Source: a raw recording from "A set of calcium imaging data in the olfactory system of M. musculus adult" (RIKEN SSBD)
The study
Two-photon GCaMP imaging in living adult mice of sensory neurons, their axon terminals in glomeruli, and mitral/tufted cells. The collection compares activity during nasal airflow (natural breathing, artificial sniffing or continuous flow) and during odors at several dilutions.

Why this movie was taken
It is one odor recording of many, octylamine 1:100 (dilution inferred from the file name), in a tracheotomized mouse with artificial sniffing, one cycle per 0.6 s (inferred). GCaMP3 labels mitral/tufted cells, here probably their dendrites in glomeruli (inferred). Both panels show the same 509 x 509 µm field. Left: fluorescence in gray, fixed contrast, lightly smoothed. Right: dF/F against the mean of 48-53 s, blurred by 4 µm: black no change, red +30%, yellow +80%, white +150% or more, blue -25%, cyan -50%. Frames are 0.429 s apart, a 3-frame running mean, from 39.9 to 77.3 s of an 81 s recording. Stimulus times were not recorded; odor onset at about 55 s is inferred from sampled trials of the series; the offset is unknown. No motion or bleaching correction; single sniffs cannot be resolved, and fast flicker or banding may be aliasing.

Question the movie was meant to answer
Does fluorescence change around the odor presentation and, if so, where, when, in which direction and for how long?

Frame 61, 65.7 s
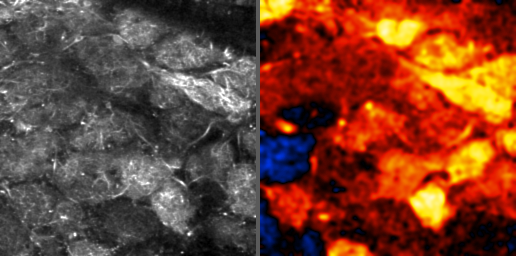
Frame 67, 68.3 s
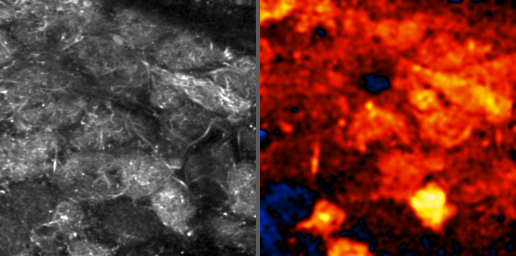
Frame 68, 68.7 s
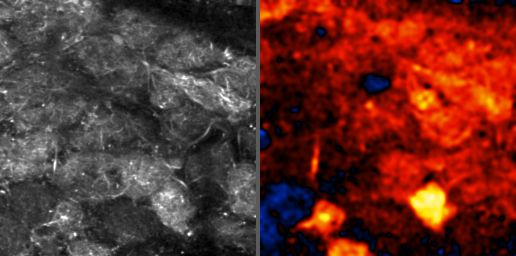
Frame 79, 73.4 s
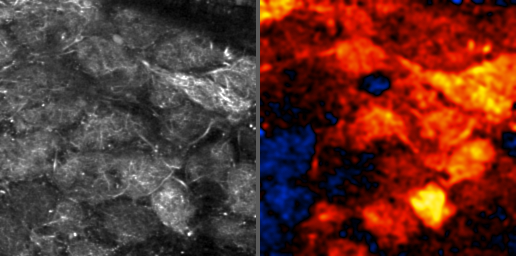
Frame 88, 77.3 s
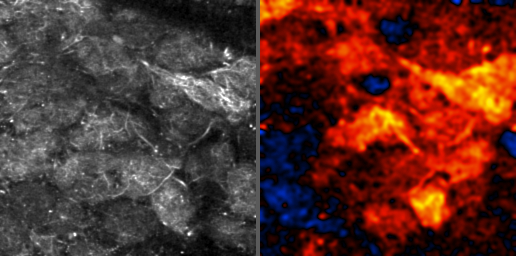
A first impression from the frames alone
A glomerulus nearly silent during octylamine that is recruited only after the probable offset. Seen: this dim domain stays near reference, with a few spots slightly below, through most of the odor (58.0-66.6 s) while almost all neighbours are strongly active. It begins to rise around 69.6 s and remains clearly raised (about +30%) to near the end. The notes mention the rise but not that the glomerulus had almost no odor response. Leftover calcium cannot explain this. Inference: high-concentration odor may hold it silent through lateral or presynaptic inhibition so that the falling residual odor can drive it, or it may be a slow rebound. In the first case its concentration tuning would be inverted.

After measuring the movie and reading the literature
A smell unit that lights up late
In one mouse's olfactory bulb, one glomerulus barely responds during the first several seconds of a strong octylamine odor and brightens mainly in the 10 s after the odor seems to end, in 3 of 3 repeats; the cause is untested.

What could not be tested comes first: no lower dilution, blank, sensory-input imaging, receptor block or odor trace was available, so the cause is open. All three movies are apparently one animal.

Seen: a dim glomerulus near the lower edge of the field gains only 4.5-6% at 56-60 s of strong octylamine, in 3 of 3 trials, while the rounded neighbour gains 77-137%. By 74-77 s it stands 41-52% above rest in 3 of 3. The late map has the shape of the glomerulus and correlates 0.83-0.89 between trials.

When it starts is less certain. The field drops fastest at 67.6-68.4 s, the best estimate of odor offset. Uncorrected, the glomerulus leaves baseline at 63-65 s, before that, and trial 7 reaches +27%, dips at offset and climbs again. After subtracting haze from a dark strip beside it, the crossing moves to 68.6-69.9 s. It is recruited mostly after offset; 'only after' is not established.

Simple artefacts do not explain the late rise. It runs opposite to the bright neighbour (correlation -0.70 to -0.92), forms a plateau, barely appears to the south, and drift is at most 0.05 pixels. Averaging over three frames is far too short to produce it. There was little earlier calcium to be left over.

Two results weaken a special role for it. Of 21 other regions, 5, 10 and 10 also rise after offset and only 9, 5 and 5 fall, so a shared rebound is a serious rival. Another domain is quiet early and active late in 2 of 3 trials.

I still slightly favour release from suppression by high concentration (about 40%): during odor the domain brightens less than dark gaps, so haze subtraction puts it 11-15% below rest at 56-60 s in 3 of 3 trials. But the subtraction assumes uniform haze, and the uncorrected signal never falls. Shared rebound is about 30%, slow odor build-up about 20%.

The source paper could not be read; the record has no text. The nearest paper opened, PMC3578271, found OFF responses in 2% of 91 responding glomerular regions. PMC11908152 found that nearly half of mitral/tufted glomeruli lose response at high concentration, and PMC8059884 found slowly increasing glutamate input in weakly responsive glomeruli, which favours an input-side origin. What is left as new is the slow time course in one domain. A dilution series would decide: suppression predicts a prompt response to weak octylamine; late arrival or rebound predicts none or a weaker one.

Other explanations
1. Slow post-offset rebound or recurrent/state-related activity shared by many domains, about 30%. For: 5, 10, 10 of 21 other regions rise after offset; slope maps correlate 0.75-0.84 between trials. Against: this domain had little odor response and begins to rise before offset in the uncorrected trace.

2. Slow arrival or build-up of a sticky amine in a remote part of the nose, about 20%. For: gradual rise, starting during odor in the uncorrected trace. Against: continues about 10 s after the inferred offset, though mucus retention could do that (inference).

3. Return of airflow- or baseline-driven activity, about 5%. Against: it ends +41 to +52% above the pre-odor level with sniffing inferred unchanged.

4. Optical spill, motion, focus, averaging or display, about 5%. Against: anticorrelation with the bright neighbour, plateau, no drift, preserved texture, gray and color panels agree. A slight focus change is not fully excluded: core texture falls to 0.84-0.90, as expected also from activity. Out-of-focus haze does affect the small signal before offset.

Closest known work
Nearest: PMC3578271 (opened at passages), mouse juxtaglomerular imaging. OFF responses verified with three odor durations; of 91 responding glomerular regions 87% ON, 11% inhibited, 2% OFF. Same: a glomerular region active after odor offset. Differs: transient OFF responses of juxtaglomerular cells; here a rise over about 10 s in mitral/tufted dendrites (inferred). Left as new: only the slow time course, in one domain, one odor, one animal.

PMC11908152 (opened at passages), mitral/tufted glomeruli in awake mice: nearly half rise then fall with concentration; interglomerular inhibition explains it in a model. Differs: measured during odor; no post-offset recruitment in the passages read.

PMC8059884 (opened at passages), glutamate on mitral/tufted dendrites: slowly increasing responses recruited in weakly responsive glomeruli at higher concentration; suppressive calcium responses nearly always accompanied by glutamate suppression. Same: slow rise in a weak glomerulus. Differs: short odors; favours an input-side origin over lateral inhibition.

PMC6397952 (opened at passages): some mitral/tufted cells respond to concentration decrements, within a sniff. Differs in time scale.

PMC7335155 (abstract only): antagonism in sensory neurons.

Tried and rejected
Rejected as causes of the late rise: light from the second rounded tuft and lateral drift; display; saturation; leftover calcium. The 3-frame running mean smears events by about 0.4 s, far less than the rise; the movie starts at 39.9 s and ends at 77.3 s, so slow return to baseline is not seen.

My own claims that failed on recheck: 'neighbours fade' (only 9, 5, 5 of 21 regions fall) and a firm start before offset (moves to 68.6-69.9 s after local haze subtraction). Uniqueness also fails in 2 of 3 trials.

Undecided: whether the domain is truly suppressed during odor. Searches for the source paper and on odor afterimages and depolarization block gave no closer match.

